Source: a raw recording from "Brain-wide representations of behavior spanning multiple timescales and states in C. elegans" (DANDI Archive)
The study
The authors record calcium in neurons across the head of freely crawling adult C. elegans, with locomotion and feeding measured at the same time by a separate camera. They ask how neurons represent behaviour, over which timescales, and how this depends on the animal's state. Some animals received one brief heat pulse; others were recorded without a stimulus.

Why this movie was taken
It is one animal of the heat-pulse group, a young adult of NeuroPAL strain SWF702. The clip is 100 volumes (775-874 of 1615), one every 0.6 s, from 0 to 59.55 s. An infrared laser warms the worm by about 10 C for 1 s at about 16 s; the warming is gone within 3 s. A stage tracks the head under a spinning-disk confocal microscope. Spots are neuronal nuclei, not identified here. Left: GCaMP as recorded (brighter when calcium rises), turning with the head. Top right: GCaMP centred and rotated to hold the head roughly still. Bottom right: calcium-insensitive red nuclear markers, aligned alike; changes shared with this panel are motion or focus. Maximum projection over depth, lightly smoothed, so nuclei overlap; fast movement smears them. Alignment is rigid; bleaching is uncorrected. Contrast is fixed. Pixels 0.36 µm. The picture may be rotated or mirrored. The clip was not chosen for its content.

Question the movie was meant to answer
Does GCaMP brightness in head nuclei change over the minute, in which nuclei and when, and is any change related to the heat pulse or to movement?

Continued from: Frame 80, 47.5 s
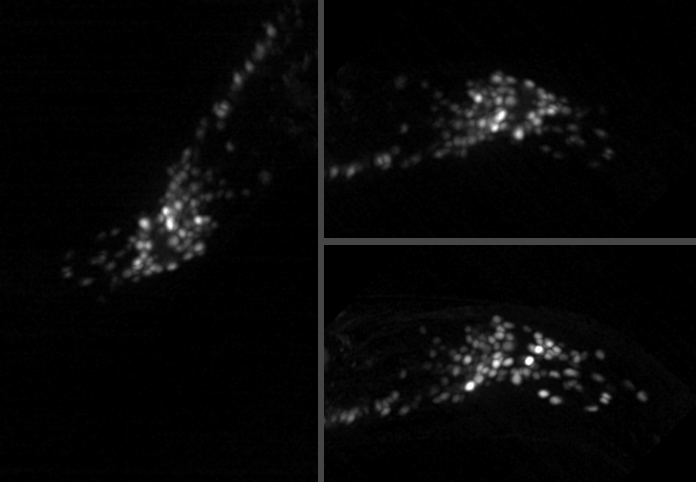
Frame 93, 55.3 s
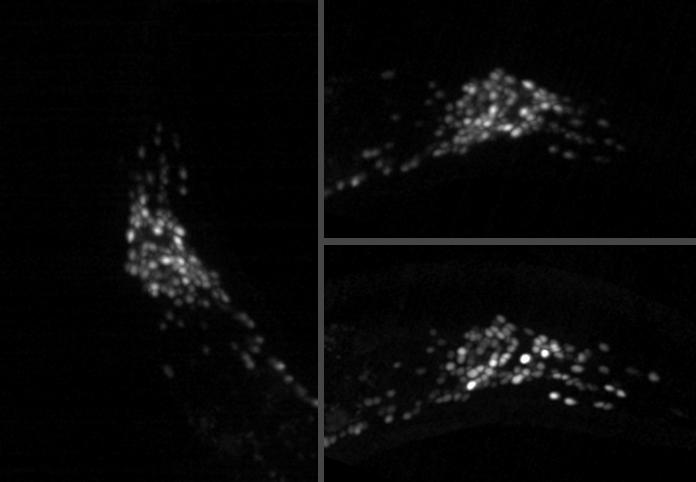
The worm carries out a second large ventral turn, as it did after the previous reversal. From 47.5 to 55.3 s, neck and nose both rotate ventrally by somewhat over 100 degrees, while the head keeps a ventral bend. The turn is steadier than the first, although nuclei blur briefly at about 50.5 and 53.5-54.7 s. Recorded velocity is forward, falling from about 0.05 to 0.01 mm/s, so the neck follows a ventrally bent nose around a curve as the worm slows. Sustained ventral head-muscle contraction probably maintains the curve.

Calcium again falls in the bright group as the turn proceeds. The two central nuclei stand out until about 49.9 s, then weaken, the foremost by roughly a fifth by 55.3 s. The dorsal nucleus that had been bright since 43.9 s declines gradually from about 48.7 s. The ventral-edge nucleus is still fairly bright at 49.9-51.7 s before it weakens further, while the red marker near it does not fall with it. The forward dorsal nucleus moves the opposite way, rising steadily through the turn to nearly twice its level at 47.5 s by 54.1-55.3 s, with flat red signal, as it did in the first turn and at the same place on the dorsal edge. Opposite changes in different nuclei, repeated in two turns, cannot be due to focus or bleaching alone and suggest activity linked to the reversal-forward cycle rather than directly to warming.

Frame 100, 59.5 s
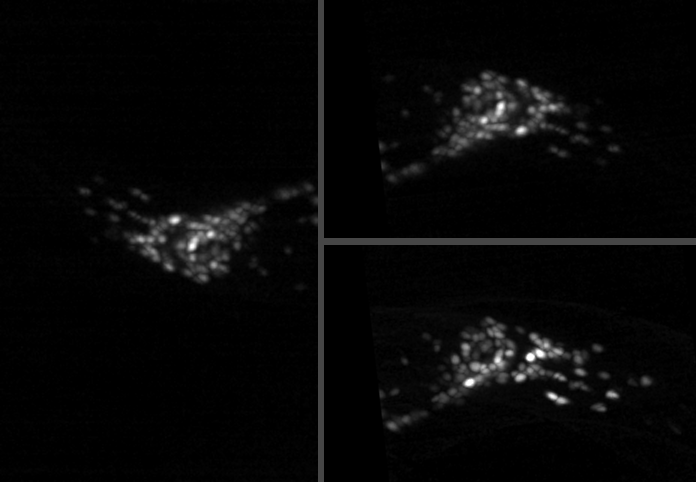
The worm enters a third reversal since the pulse, recorded from 56.6 s at about -0.04 mm/s, and its most consistently bright neurons rise again as it does. Until 56.5 s it holds its ventral bend almost still. The far end of the neck then swings toward the ventral side and the head follows, its heading rotating dorsally by roughly 60 degrees by 59.5 s, which undoes much of the previous turn while the ventral bend remains. Retracing a curve in this way is what backing along the same path produces, as at about 40 s.

The foremost central nucleus brightens from 57.1-57.7 s and the ventral-edge nucleus from about 58.3 s, each by roughly a quarter, with little change in the red markers, so calcium is probably rising in both. The forward dorsal nucleus fades, as it did when the previous reversal began. This repeat, over 40 s after the pulse, strengthens the link to the reversal-forward cycle rather than to warming. The ventral-edge nucleus behaved in the same way before the pulse, high during the reversal at 0-6 s and declining over the forward run to 15.6 s, which points the same way. Whether heat promoted the later reversals remains unproven.

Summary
Head sensory neurons feed interneurons that select crawling, reversal or turning, and motor neurons then bend the head; calcium in their nuclei reports this activity over seconds. With locomotion recorded by the separate camera, the minute divides into cycles: a spontaneous reversal (0-6.0 s), a forward run with repeated ventral head bends (to about 15 s), a reversal after the pulse (16.9-28.3 s) followed by a ventral turn of roughly 150 degrees by 34.9 s, a second reversal (37.3-46.3 s) and ventral turn, and a third reversal from 56.6 s. No pharyngeal pumping was recorded. The ventral-edge nucleus, and less clearly the foremost central one, were high in reversals and declined during forward runs and turns. A forward dorsal nucleus did the opposite, and a dorsal nucleus in the rear ganglia was brightest around the ends of reversals. At the pulse GCaMP dimmed across the head by about a quarter relative to red, most simply an effect of warming, and recovered within about 2 s. "Ventral" is presumed from the nerve-cord chain.

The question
The movie answers this largely for movement and only partly for heat. GCaMP changes in a few nuclei rather than across the circuit. The ventral-edge nucleus fell by about a third over the forward run before the pulse, rose again by about 25 s, was lower by 34.9 s, high at 40.9-46 s, low by 52-55 s and rising at 59 s. The nearby red marker varied too, but did not follow this whole sequence. The forward dorsal nucleus rose in each forward period (weakly before 15.6 s, strongly at 28-35 and 46-55 s) and fell in each reversal, with flat red signal. Both patterns therefore follow direction of movement. The reversal began within about 1 s of the pulse, and two other heated worms began at the same time, so heat probably triggered it; the nuclei's changes are explained by the movement and not shown to be heat-specific. Warming and smearing hide any fast calcium response, the brightest nuclei saturate the display, and no nucleus is identified.

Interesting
1. The ventral-edge and forward dorsal nuclei change in opposite directions across reversals and forward runs. They may belong to competing backward and forward groups; in other work AVA (backward) and RME (forward) are anticorrelated [PMC13661047], but neither is identified here. Confidence is moderate for the pattern, low for identity. NeuroPAL identification and tracked 3D traces normalised to red would test it.

2. A dorsal nucleus climbed late in the two reversals after the pulse, peaked near their ends (about 28 and 44-48 s) and decayed going forward; it was also bright just after the reversal that ended at 6.0 s. Another nucleus just behind the central one lit up around the switches near 29-30 and 46 s. They might help end reversal or start the turn. Confidence is low to moderate, with overlap possible. Aligning traces to many reversal ends, and silencing each neuron, would test this.

3. Reversals kept recurring for over 40 s after the pulse. This need not be a lasting escape state: this worm had reversed before the pulse, and three unheated worms of the dataset made three to six reversals a minute. Confidence that heat changed the later rate is low. Reversal rates in many heated, sham and AFD-defective worms would separate these.

